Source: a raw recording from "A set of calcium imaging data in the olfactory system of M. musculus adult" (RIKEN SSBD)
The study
In vivo two-photon GCaMP imaging of sensory neurons, their axon terminals in olfactory bulb glomeruli, and mitral/tufted cells, comparing activity during nasal airflow (natural breathing, artificial sniffing or continuous flow) and during odors at several dilutions.

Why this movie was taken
One of many recordings, here the olfactory bulb of a living mouse with benzaldehyde 1:10000 and one artificial sniff per 0.6 s (odor, dilution and airflow inferred from labels and signals). The signal is thought to come from mitral/tufted cell dendrites in glomeruli (inferred); GCaMP variant not recorded. Both panels show the same 509 x 24 µm strip, 0.66 µm per pixel. Top: gray fluorescence. Bottom: dF/F against the 41-46 s mean; black no change, red +30%, yellow +80%, white +150% or more, blue -25%, cyan -50%, blurred by 4 µm. 188 frames, 0.106 s apart, each averaging three scans, cover 41.0-60.8 s of 315 s. The first of six odor presentations begins at about 48 s (inferred; not recorded). No motion or bleaching correction.

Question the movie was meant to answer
Does fluorescence along the strip change with the sniff cycle or around odor presentation, and if so when, where and in which direction?

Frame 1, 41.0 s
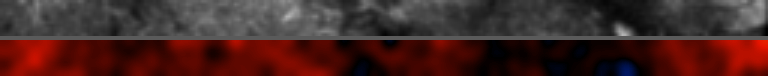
The strip crosses olfactory bulb neuropil, probably the apical dendritic tufts of mitral and tufted cells inside several neighbouring glomeruli. In each glomerulus, axons of sensory neurons sharing one odorant receptor release glutamate onto these tufts, while periglomerular and other local interneurons adjust the response. Calcium entering active dendrites brightens GCaMP, so the signal follows spiking and synaptic drive with a lag. Work elsewhere shows that many sensory neurons also respond to air pressure, so airflow without added odor can drive glomeruli rhythmically. The recording asks how such a rhythm, if present, changes when dilute benzaldehyde arrives, inferred at about 48 s.

The bulb is now in its pre-odor state, yet the dendrites are not uniformly at their average. Calcium signal stands roughly 10 to 30% above the baseline mean at both ends and through much of the strip between the first end and the middle, while a stretch beyond the middle sits near zero. Different glomeruli are therefore probably being driven to different degrees, perhaps by a recent sniff, though one frame cannot establish a cycle. The small dip at the compact bright structure could be tissue movement rather than inhibition.

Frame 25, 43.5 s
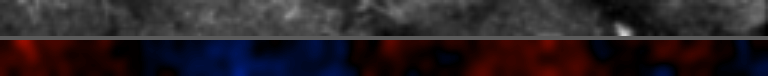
The dendrites rise and fall repeatedly before the inferred odor onset, so calcium is probably following airflow rather than benzaldehyde. At the far end the signal swings from about 20 to 25% above the mean to about 20 to 25% below it and back several times within 2.5 s, once per 0.6 s. A sister recording of the same field under continuous airflow has no such rhythm, which points to the air pulses themselves, with pressure on sensory neurons as a likely source [PMC7378796].

The glomeruli do not move in step. The stretch between the first end and the middle is already back at its mean at 41.4 s and about 12% above it at 42.7 s, when the first end is still low or near its mean; at 43.5 s the order is reversed. Placed on a 0.6 s cycle, the first end lags by roughly 0.08 s, perhaps through differences in receptor input or local inhibition. The compact bright structure stays nearly constant, which argues against a change in illumination, though not against small tissue movements.

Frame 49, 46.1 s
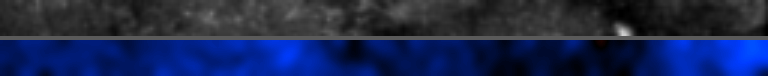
The mitral and tufted dendrites keep loading and clearing calcium with each presumed sniff, and at 46.1 s nearly the whole strip is in the trough between two sniffs. The far end, about 20 to 25% below the mean now, had been about 20 to 25% above it at 44.0 s and below it by 44.2 s, so calcium is removed fast enough for GCaMP to reset between cycles. Because zero here is the average over many cycles, this low need not mean inhibition, and it precedes the inferred odor.

Folded onto a 0.6 s cycle, these moments fit one repeating sequence. The stretch before the middle rises first, the first end follows about 0.1 s later, and the tissue just past the middle is at least as late, raised at 44.8 s while that earlier stretch is low. Different receptor inputs or local inhibition probably set these delays. The compact structure stays steady, so breathing-linked tissue movement can contribute only a little.

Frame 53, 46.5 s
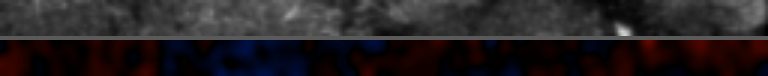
The dendrites load calcium in a single wave that outlasts no more than part of a sniff cycle, and the order previously inferred by folding is now directly visible. From the shared trough, the stretch before the middle recovers first, at its mean at 46.2 s and about 13% above it at 46.3 s. The far end crosses next and peaks at 46.3 to 46.4 s about 15 to 20% above its mean, the first end is raised at 46.4 s, and tissue past the middle only edges above its mean by 46.5 s. Different glomeruli thus probably receive the same air pulse through differently timed receptor input or inhibition.

The early stretch falls from about 10% above its mean to slightly below it in one 0.1 s step, close to half of its whole swing. A fast GCaMP variant could follow that, though the variant is not recorded. A slender process there also brightens at 46.2 to 46.3 s, but the compact structure hardly moves or dims, so tissue moving through focus probably adds little to the calcium signal.

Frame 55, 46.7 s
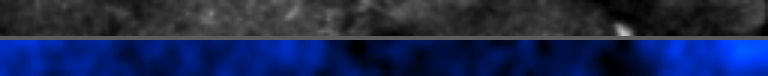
The dendrites empty their calcium into the next trough, which falls about 0.6 s after the one at 46.1 s. Peak and trough have now been followed through one whole cycle, so the rhythm no longer rests on folding separate moments together. It still precedes the inferred odor, which favors airflow as the drive.

The glomeruli leave the wave in roughly the order they joined it. The stretch before the middle, already slightly below its mean at 46.5 s, is clearly low at 46.6 s together with both ends, while tissue past the middle stays near its mean and only dips slightly by 46.7 s. That later tissue probably receives a weaker, delayed input or stronger local inhibition.

The far end falls furthest, from just above its mean to about 20 to 25% below in 0.2 s. The compact structure and slender process hold their places, so movement explains little of this drop.

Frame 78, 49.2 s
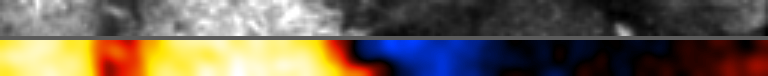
The bulb has switched from shared airflow modulation to a strong, selective response, probably because benzaldehyde has reached the sensory neurons. Through 48.7 s the dendrites keep their modest rhythm, with the far end swinging about 20 to 25% either side of its mean. Then, in a single 0.1 s step, the first end and the stretch before the middle jump from near their means to about 80 to 150% above them at 49.2 s, with no such rise yet beyond the middle. Both probably belong to glomeruli whose receptors bind this odor. The dim gap between them, raised far less, is probably interglomerular tissue. The steady compact structure argues against movement or illumination causing so large a rise.

Just past the middle, dendrites fall about 15 to 20% below their mean, slightly deeper than their earlier dips here. Local interneurons driven by the active glomeruli may be inhibiting them, but a late sniff trough could contribute, so later cycles must show whether it persists.

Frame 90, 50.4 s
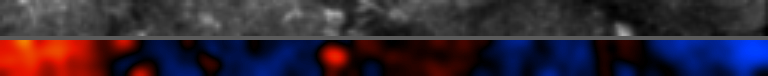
The odor response comes in two waves about 0.6 s apart, and the glomeruli join it at different times. The stretch before the middle falls to about 20% above its mean at 49.7 s, returns above 100% at 49.8 s and has emptied to just below its mean by 50.4 s. This spacing fits the sniff schedule, but a sister recording under continuous airflow also shows two waves, about 0.8 s apart, so pulsed odor or bulb circuitry could help pace them. The first end holds more calcium between waves, probably through longer receptor drive or slower clearance.

A third, dome-shaped glomerulus about 100 µm wide starts at 49.3 s, reaches about 85% at 49.4 s and only about 50% at 50.0 s. The far end also rises to about 30 to 35% at 49.3 and 49.9 s, roughly twice its sniff peaks, so the odor probably drives it weakly too. The depression just past the middle is gone by 49.5 s, which weakens the case for sustained inhibition.

A 15 µm body at the stretch's edge lights up by 49.8 s and outlasts its neighbors, perhaps an external tufted cell soma clearing calcium slowly.

At 50.4 s no third wave has appeared. The odor may be fading, or inhibition may follow the strong drive.

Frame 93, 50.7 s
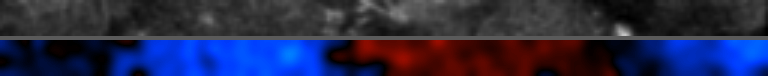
The odor-driven glomeruli now empty their calcium instead of firing again, while dendrites beyond the middle gain some. The first end falls from about 30% above its mean to about zero in 0.3 s, roughly halving at each step. That speed makes slow clearance a poor explanation for its earlier persistence and favors longer receptor drive. The stretch before the middle sinks to about 25% below its mean, while the body at its edge fades more gradually and ends near its mean, still above its surroundings.

Just past the middle, tissue rises to about 10 to 15% above its mean, and the dome-shaped glomerulus follows from slightly below to slightly above. A similar rise past the middle follows the odor in a sister recording under continuous airflow, so it is probably a response to the odor ending, perhaps release from inhibition, rather than a sign of a sniff. The far end does show a small, incomplete rise at 50.5 s, on the 0.6 s schedule, so airflow probably continues. Waning odor, receptor adaptation or inhibition after strong drive remain possible reasons for the missing third wave.

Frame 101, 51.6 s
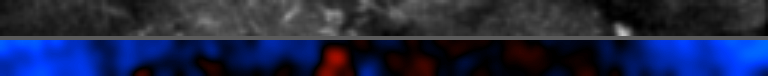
The olfactory bulb is still being paced by sniffs, but the dendrites that answered the odor most strongly have gone quiet. At the far end, calcium climbs from about 35% below its mean at 50.9 to 51.0 s to near it at 51.2 s, then falls back by 51.5 s. This fits the 0.6 s cycle, so missing airflow does not explain the lost response, although the peak no longer reaches its pre-odor height.

The first end sinks gradually to about 25% below its mean without a clear cycle. The stretch before the middle regains only part of its loss at 51.2 s, then approaches its mean at 51.6 s while both ends stay low, as in the pre-odor order. A sister recording under continuous airflow shows a shallower undershoot in the same places, so it follows the odor response rather than depending on sniff pulses. Receptor adaptation, presynaptic inhibition or lingering local inhibition could produce it.

The edge body brightens again alone from 51.3 s, which slow clearance cannot explain. Renewed firing probably does, because the same body brightens again after the odor in that sister recording, where no air pulse could shift the focus.

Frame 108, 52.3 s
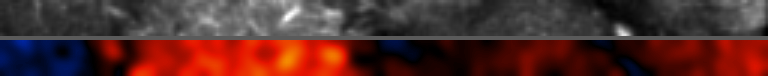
The stretch before the middle regains its sniff-paced calcium rise, now on top of a raised level. It climbs to about 22% above its mean at 51.8 s, drops only to its mean at 52.0 to 52.1 s, and rises again to about 30% at 52.3 s, with hotspots near 50%. Before the odor its peaks were near 12 to 18% and its troughs about 14% below, so the whole cycle has shifted upward. In a sister recording under continuous airflow the same stretch recovers from its undershoot into a broad rise of about 40% at this stage, without sniff pulses. The extra calcium is therefore probably a delayed odor aftereffect, such as rebound firing or residual odor drive, with the airflow rhythm riding on it.

The first end stays below its mean, rippling between about 25 and 5% below, so its recovery is slower. Local adaptation or presynaptic inhibition of its receptor input could explain this better than a change in airflow.

The far end again swings widely, from about 20 to 30% below at 52.1 s to about 20% above at 52.3 s. The slender process brightens with each rise of the stretch, as it does without sniffs in the sister recording, so calcium rather than focus movement probably accounts for most of it.

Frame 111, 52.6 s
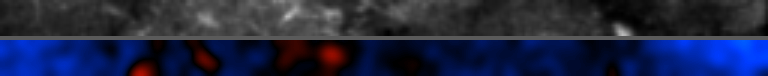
The dendrites clear one sniff's calcium and reach a shared low about 0.6 s after the one at 52.0 to 52.1 s, so airflow pacing continues. The far end falls from about 20% above its mean to about 20% below in 0.3 s, while the first end sinks from roughly 5% to about 15% below.

The stretch before the middle now crosses its mean after the far end, still about 10% above it at 52.5 s, when the far end is already below. Before the odor it crossed first. It starts from a higher peak and bottoms out at its mean rather than 14% below it, so the later crossing probably reflects its raised post-odor level more than a change in timing.

At 52.6 s that stretch is at about its mean, but the edge body and two smaller spots remain about 15 to 20% above. Individual juxtaglomerular cells or thick dendrites may still be more active after the odor, or may clear calcium more slowly than fine tufts.

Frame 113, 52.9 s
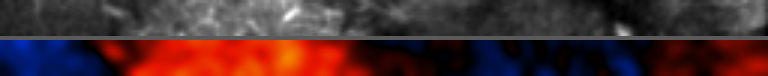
The dendrites receive the next sniff on schedule, about 0.6 s after the 52.3 s peak, and the stretch before the middle again loads calcium first. By 52.8 s it has climbed from its mean to about 13% above, while the far end has barely left its trough. At 52.9 s the stretch reaches about 35%, and the far end jumps from roughly 20% below to 10 to 15% above. The lead is thus the same as before the odor, which supports an unchanged order of input.

The peak is slightly higher than at 52.3 s and more than twice the pre-odor peaks. Airflow alone did not drive this stretch so far before the odor, so an odor aftereffect probably still adds to each sniff. The first end remains about 10 to 20% below its mean, so its recovery still lags, while tissue just past the middle rises only slightly.

The strongest rise, about 50 to 55%, lies on the slender process. The same process brightens after the odor under continuous airflow in a sister recording, so dendritic calcium probably dominates any focus shift there.

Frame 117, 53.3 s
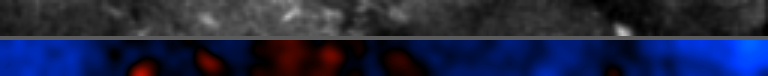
The dendrites finish this sniff's calcium wave and reach a shared low about 0.6 to 0.7 s after the last. The stretch before the middle holds about 33% above its mean at 53.0 s, drops to about 20% by 53.1 s and is near its mean by 53.2 to 53.3 s. The far end peaks at about 20 to 25%, is just below its mean at 53.2 s and reaches about 20 to 25% below at 53.3 s. Both begin falling together, so the stretch's later crossing mostly reflects its higher level after the odor.

The first end climbs to about its mean at 53.1 s, higher than its last two peaks, before falling about 15% below. Its sniff drive is therefore probably recovering from adaptation or inhibition. Tissue just past the middle rises weakly and peaks latest, as before the odor.

The edge body sinks from about 40 to about 10% above its mean with the others but stays brighter than its surroundings, consistent with slower somatic clearance or continued firing.

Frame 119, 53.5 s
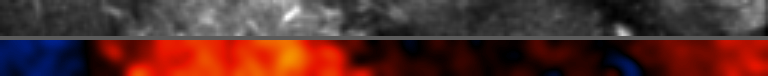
The stretch before the middle loads calcium from the next sniff on schedule, about 0.6 s after the 52.9 s rise. Most of its gain comes in one 0.1 s step, from near its mean to about 24% above at 53.4 s, then slows to reach about 37% at 53.5 s. Successive peaks have crept up from 22 to 31, 34 and now 37%, and the lows between them stay near the mean, so this stretch is still well above its pre-odor range of roughly 15% either way. Steady airflow drive does not explain that. A slow odor aftereffect beneath the sniff rhythm fits better, either rebound after inhibition or lingering odor.

The far end again follows about one frame later, still 5 to 10% low at 53.4 s before reaching about 20% above its mean, its pre-odor height. Tissue past the middle only just exceeds its mean, while the first end has recovered only to about 5 to 10% below.

The slender process brightens most, to about 55%. A narrow loss beside the compact structure suggests slight tissue movement, which may contribute locally but hardly explains the broad, staggered rise.

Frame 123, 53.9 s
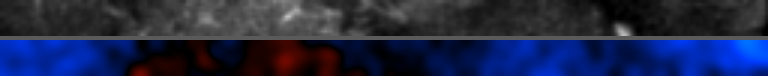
The dendrites clear this sniff's calcium into a widely shared trough about 0.6 s after the last, so airflow still sets the pace. The stretch before the middle holds at roughly 30% above its mean at 53.6 s, more than halves by 53.7 s and is at about its mean by 53.8 s. The far end drops further, from about 20% above to 13% below by 53.8 s and 20 to 25% below by 53.9 s.

At 53.9 s the stretch has edged back above its mean while both ends still sink. The gain is only about 5%, but it falls where earlier cycles began, so it probably leads into the next sniff. Its lows still stop near the mean, so its raised level after the odor persists.

The first end peaks just below its mean at 53.6 s, no higher than at 53.1 s, then falls about 15% below. Its recovery from adaptation or inhibition is therefore not steady. The dome-shaped glomerulus peaks weakly around 53.6 s, then dips 10 to 15% below its mean.

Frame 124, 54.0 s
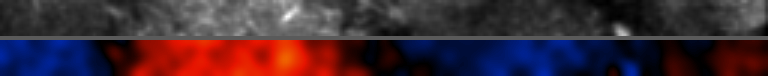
The dendrites take up calcium from the next sniff about 0.6 s after the 53.4 s rise. The stretch before the middle jumps from near its mean to about 28% above it, so its small gain at 53.9 s was probably the start of this sniff. It is again well above its pre-odor height of about 15%, so the odor aftereffect probably still lifts it.

The far end turns from about 20% below its mean to roughly 5 to 10% above in the same 0.1 s step, a gain about as large as the stretch's. It was still sinking when the stretch had begun to recover, so its delay is probably a true later onset, through later receptor input or inhibition, not just a deeper starting level.

The first end regains only part of its loss, to about 10% below, and the dome-shaped glomerulus is still low. The narrow loss beside the compact structure returns at the same phase as at 53.5 s, which suggests sniff-linked tissue movement too slight to explain the broad changes.

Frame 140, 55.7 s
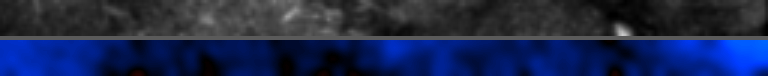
The dendrites keep loading and clearing calcium in step with presumed sniffs for about three more cycles, ending in a strip-wide trough at 55.7 s. The far end alternates, from about 20% above its mean at 55.4 s to 20 to 25% below 0.3 s later. At 54.6 and 55.2 s the stretch before the middle is already raised while both ends are low, so it still leads.

The dome-shaped glomerulus is raised about 5 to 10% at 54.9 s, as the others are leaving their peak, which supports its late phase without a strong odor response.

The first end rises slightly above its mean at 55.4 s, its highest point since the undershoot, and its swing is again about as large as before the odor, so adaptation or inhibition there is probably easing. The stretch is settling: its peaks fall from about 31% at 54.1 s to 25% and then 24%, and its lows deepen from near the mean to about 10% below. The swing itself stays close to its pre-odor size, so a slow odor aftereffect is probably fading beneath a steady airflow rhythm.

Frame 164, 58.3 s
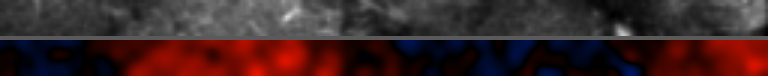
The dendrites continue their airflow rhythm for about four more presumed cycles, and the order in which glomeruli load calcium is unchanged. At 57.0 s the stretch before the middle stands about 10% above its mean while both ends are low. At 57.4 s only the dome-shaped glomerulus is raised, by about 5%, which again supports its late phase.

The stretch now peaks at about 17 to 21% in each cycle and falls 10 to 12% below its mean between most of them. Both values are close to the pre-odor range, so the post-odor elevation that had been fading has mostly gone, leaving airflow as the main drive. A residue of about 5% could be lingering gain or baseline drift.

The first end peaks about 5% above its mean in each cycle, so adaptation or inhibition there has eased, though its peaks remain lower than most pre-odor ones.

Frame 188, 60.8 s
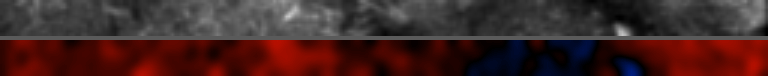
The glomeruli end the movie still paced by airflow, with about four more presumed cycles fitting 0.6 s. At 58.3 and 59.5 s, two cycles apart, the activity pattern nearly repeats: the stretch before the middle stands about 17 to 19% above its mean and the far end about 15 to 20%. At 60.0 s only that stretch is slightly raised, so it still leads; at 60.4 s only tissue just past the middle is, supporting its late phase. The odor therefore seems to have altered response strength and level without lasting disruption of this order.

The first end stands about 10% above its mean at 60.8 s, its highest since the undershoot and within its pre-odor range, after several peaks of only 4 to 5%. Adaptation or inhibition there has probably largely lifted, some 11 s after its strong odor response, although one peak cannot show stable recovery and its average remains slightly low. The stretch's peaks and lows are both within a few percent of their pre-odor values.

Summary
Sensory axons excite mitral and tufted dendrites within glomeruli, local interneurons shape the response, and GCaMP reports the resulting calcium. Before the odor (41 to 48.7 s), the dendrites loaded and cleared calcium every 0.6 s, swinging about 15 to 20% either side of their means at the far end and in the stretch before the middle. A sister recording of the same field under continuous airflow lacks this rhythm, so pulsed airflow acting on sensory neurons probably drives it.

At 49.2 s the first end and the stretch before the middle jumped 80 to 150% above their means within 0.1 s, probably in response to benzaldehyde. A dome-shaped glomerulus followed one frame later, and the far end rose to about twice its sniff peaks. Two waves came 0.6 s apart, but no third at 50.4 s.

Both strong responders then sank below their means. The stretch returned by 51.8 s to a raised level: its sniff peaks grew to 37% at 53.5 s, then settled to about 20% by 56 s. The first end recovered more slowly, regaining its swing by about 55.4 s and standing about 10% above its mean at 60.8 s. Adaptation, presynaptic inhibition or local inhibition could explain the undershoot.

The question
The movie largely answers it. Fluorescence changes rhythmically in both directions: most glomeruli rise together but staggered, with the stretch before the middle leading (46.1 to 46.7 s; 52.3 to 54.0 s). The trough at 53.9 s, with that stretch already recovering, shows this order.

Around the inferred odor, fluorescence rises strongly and locally at 49.2 s, falls below the mean at 50.7 to 51.6 s, then stays raised in the stretch for several seconds while the first end remains low.

The undershoot and the raised stretch also appear under continuous airflow, so they follow the odor response rather than the sniff pulses. No sniff trace or odor valve signal is shown, and each recording gives one presentation here, so sniff pacing and benzaldehyde remain inferred. Tissue movement is too small to explain the main changes.

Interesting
1. The stretch before the middle loads calcium about 0.04 s before the far end and 0.08 s before the first end; tissue past the middle is about 0.1 s late. Receptor input or inhibition may set glomerulus-specific delays. I am fairly sure of the order, less of its cause. Faster imaging of sensory terminals and dendrites, with airflow recorded, could separate them.

2. Two strongly responding glomeruli diverge after the odor: the stretch overshoots for about 3 to 4 s, while the first end stays depressed. Rebound excitation or lingering odor may lift the first, and receptor adaptation or presynaptic inhibition may hold down the second. I am fairly sure of the difference, since continuous airflow shows it too, less of the cause. Repeated presentations, terminal imaging and GABA-B receptor block would test it.

3. A 15 µm body at the stretch's edge outlasts its neighbors and brightens alone from 51.3 s. It may be an external tufted cell firing again after the odor. I am moderately sure that it is calcium, since the same body brightens after the odor without sniff pulses. Targeted electrical recording would show firing and identify the cell.

